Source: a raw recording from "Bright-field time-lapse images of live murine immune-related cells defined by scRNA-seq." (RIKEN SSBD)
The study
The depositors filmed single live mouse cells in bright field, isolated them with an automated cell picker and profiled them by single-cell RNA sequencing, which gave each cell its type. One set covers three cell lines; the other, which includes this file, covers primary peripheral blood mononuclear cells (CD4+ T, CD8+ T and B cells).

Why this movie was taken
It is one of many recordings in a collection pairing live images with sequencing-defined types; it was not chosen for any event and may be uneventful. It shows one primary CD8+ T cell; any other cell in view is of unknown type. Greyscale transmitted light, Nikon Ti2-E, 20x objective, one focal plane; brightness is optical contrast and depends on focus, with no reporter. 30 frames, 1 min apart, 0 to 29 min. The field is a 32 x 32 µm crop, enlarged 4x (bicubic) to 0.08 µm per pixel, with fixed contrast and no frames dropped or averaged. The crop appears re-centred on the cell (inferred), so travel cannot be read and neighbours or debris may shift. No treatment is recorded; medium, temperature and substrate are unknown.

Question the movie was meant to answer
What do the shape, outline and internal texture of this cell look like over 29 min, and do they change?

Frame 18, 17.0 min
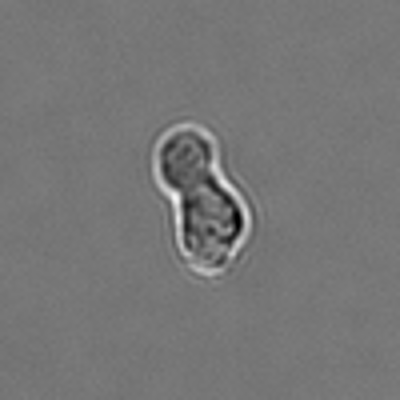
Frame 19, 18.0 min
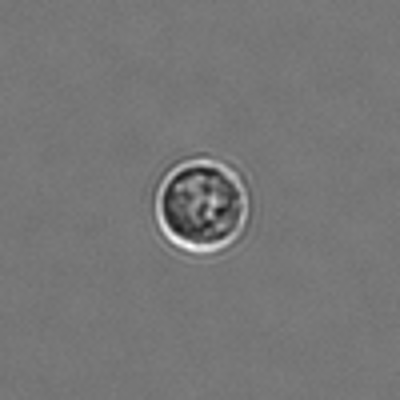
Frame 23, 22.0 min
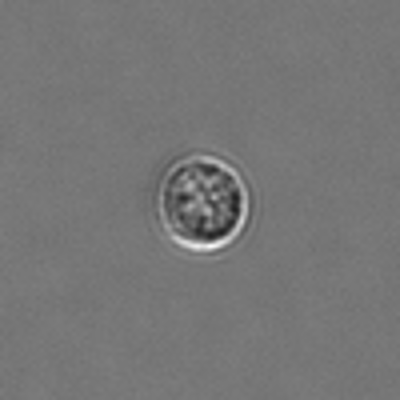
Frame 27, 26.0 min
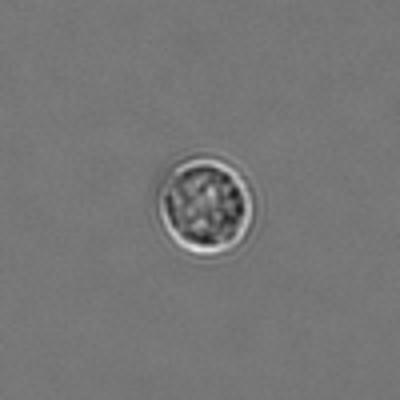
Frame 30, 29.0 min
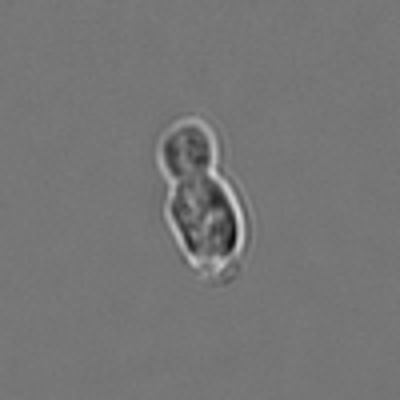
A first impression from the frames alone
Abrupt, reversible switch between a polarised cell and a stable sphere, each completed in about a minute. Seen: a 12 µm hourglass at 17 min becomes a closed sphere about 7 µm across by 18 min. It stays nearly round to 28 min, then is a 12–13 µm two-lobed cell at 29 min. Earlier compaction at 8 and 12 min always kept a stalk or cap and reversed within a minute or two. The long pause between fast transitions looks more like two states than the far end of a continuous shape cycle. Inference: loss and regain of adhesion, or a threshold in cortical tension and front-rear signalling, could cause it. A single episode cannot separate these or give a dwell time.

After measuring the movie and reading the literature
T cell rounds up, yet keeps travelling
One mouse CD8+ T cell with a trailing tail looked like a smooth ball within one minute, stayed nearly round for about ten minutes and then was elongated again a minute later, while still moving across the dish, perhaps passively, at about 10 micrometres per minute.

The tests that would settle this come first: a z-stack, contact imaging and a flow tracer. They cannot be run on these files. What follows concerns one round episode in one CD8+ T cell; none of five other movies (three CD8+, two B) repeats it.

For 17 minutes the cell looks like a moving lymphocyte with a body, ruffled end and trailing tail. Within one frame interval it is a disc 7.3 µm long, stays nearly round for 11 frames and is 12.4 µm long at the next. The description given is correct, but one minute is the sampling limit, and buds at 24, 27 and 28 min show the sphere was not inert.

The hardest rival is projection. At 17 and 18 min tight contours give almost equal volumes, and the sphere is wider than its immediate neighbours. Across nine mask settings, however, round frames average 23-33% less estimated volume than polarised ones, mean width is the same, and the halo fades. Flattening or halo bias could explain this; so could hidden lobes. I put true temporary loss of polarity at about 0.75.

A cell swap is unlikely. Faint background texture allows crops to be registered, confirmed by debris in this movie and a large object in another. The cell's former position is in view and empty at both transitions. Registration is firm at 17-18 min and weaker at 28-29.

The same registration shows that the cell travelled 277 µm, at 9.0 µm/min polarised and 10.2 round, without a detectable change. The sphere was not a halt. Passive carrying is my preferred reading at about 0.55: six of six cells share a net direction within 44-88 degrees, and one nearly round B cell moves that way. Against it, plate2_68 makes four backward steps, speed fluctuates and no flow was measured. A trailing tail in 18 of 19 frames fits crawling but also a dragged tether.

The inferred two-state switch is only partly supported. This cell has two groups of shapes, yet plate6_53 fills the gap in 14 of 30 frames, and one episode gives no dwell-time distribution. Adhesion loss and a cortical threshold remain untested.

The record does not report the event and its paper was not found. Closest is PMC10562802, which scores transient polarised and quiescent periods and intermittent adhesion in human naive CD4+ T cells. What remains is a single, clear CD8+ example in which apparent rounding did not stop travel.

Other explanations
1) End-on view or lobes hidden along the optical axis: about 0.2. For: apparent volume deficit, equal mean width, falling halo. Against: near-equal tight-contour volume at 17 and 18 min, sphere wider than adjacent frames, closed even ring for 11 minutes. Not excluded without a z-stack.
2) Tracker swap to another cell: about 0.04. Against: empty former sites, robust 17-18 registration; for: 28-29 registration is weaker. A cell that left the plane or view is not wholly excluded.
3) Far end of a continuous cycle, as a description of the shapes: about 0.3, compatible with the best explanation. For: plate6_53 intermediates and buds on the sphere. Against: empty 8.3-10.1 µm range and one unbroken run in this cell.
4) Adhesion loss as cause of rounding: about 0.25, untested. For: T cells adhere intermittently in print. Against: no speed change at either transition, though both phases could be weakly attached.
5) Calcium or contractility change: untested, about 0.15 each; causes are not exclusive.
6) Damage: about 0.03; the cell re-elongated.

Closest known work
Nearest, opened: PMC10562802, human naive CD4+ T cells in bright field. Same: frame-by-frame quiescent/polarised scoring, transient polarisation of minutes, intermittent adhesion, 6.2 µm/min non-adherent versus 14.2 adherent, mild flow washing non-adherent cells away. Differs: species, CD4+, defined stimulus and substrate; passages read do not show a polarised cell becoming round for ten minutes while travelling and then re-polarising. Left as new: only this one example and its similar round and polarised speeds.
Opened: PMC5747518, spontaneous calcium-linked pauses in T-cell motility; here displacement does not pause. PMC4328143, reversible contractility-driven switch in zebrafish progenitors; different cell and induced. PMC12457651, centrosomal-actin threshold for chemokine-induced T-cell polarisation; different trigger, and I read only excerpts.
Not opened, search hits only: PMC10651737, PMC2808253, PMC12148041.

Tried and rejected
My earlier claim that volume was roughly conserved did not survive nine mask settings as a general statement; it holds only for 17-18 min with tight contours. Mean inscribed width does not separate phases. First registration code gave invalid values; redone. In plate2_68 one step (index 19) registers poorly (ratio 1.29), so its track is less secure there. Half-crop check of 28-29 failed on the left side. Same-plate step correlation near zero (dy -0.09, dx 0.24), so no synchronous drift was shown.

Could processing create it? Bicubic enlargement and fixed contrast cannot turn a 12 µm cell into a 7 µm sphere. Re-centring hides travel and permits a swap, tested above. One plane can hide lobes. No frames were averaged or dropped according to the record, and no adjacent frames were duplicates (minimum mean difference 2.9).

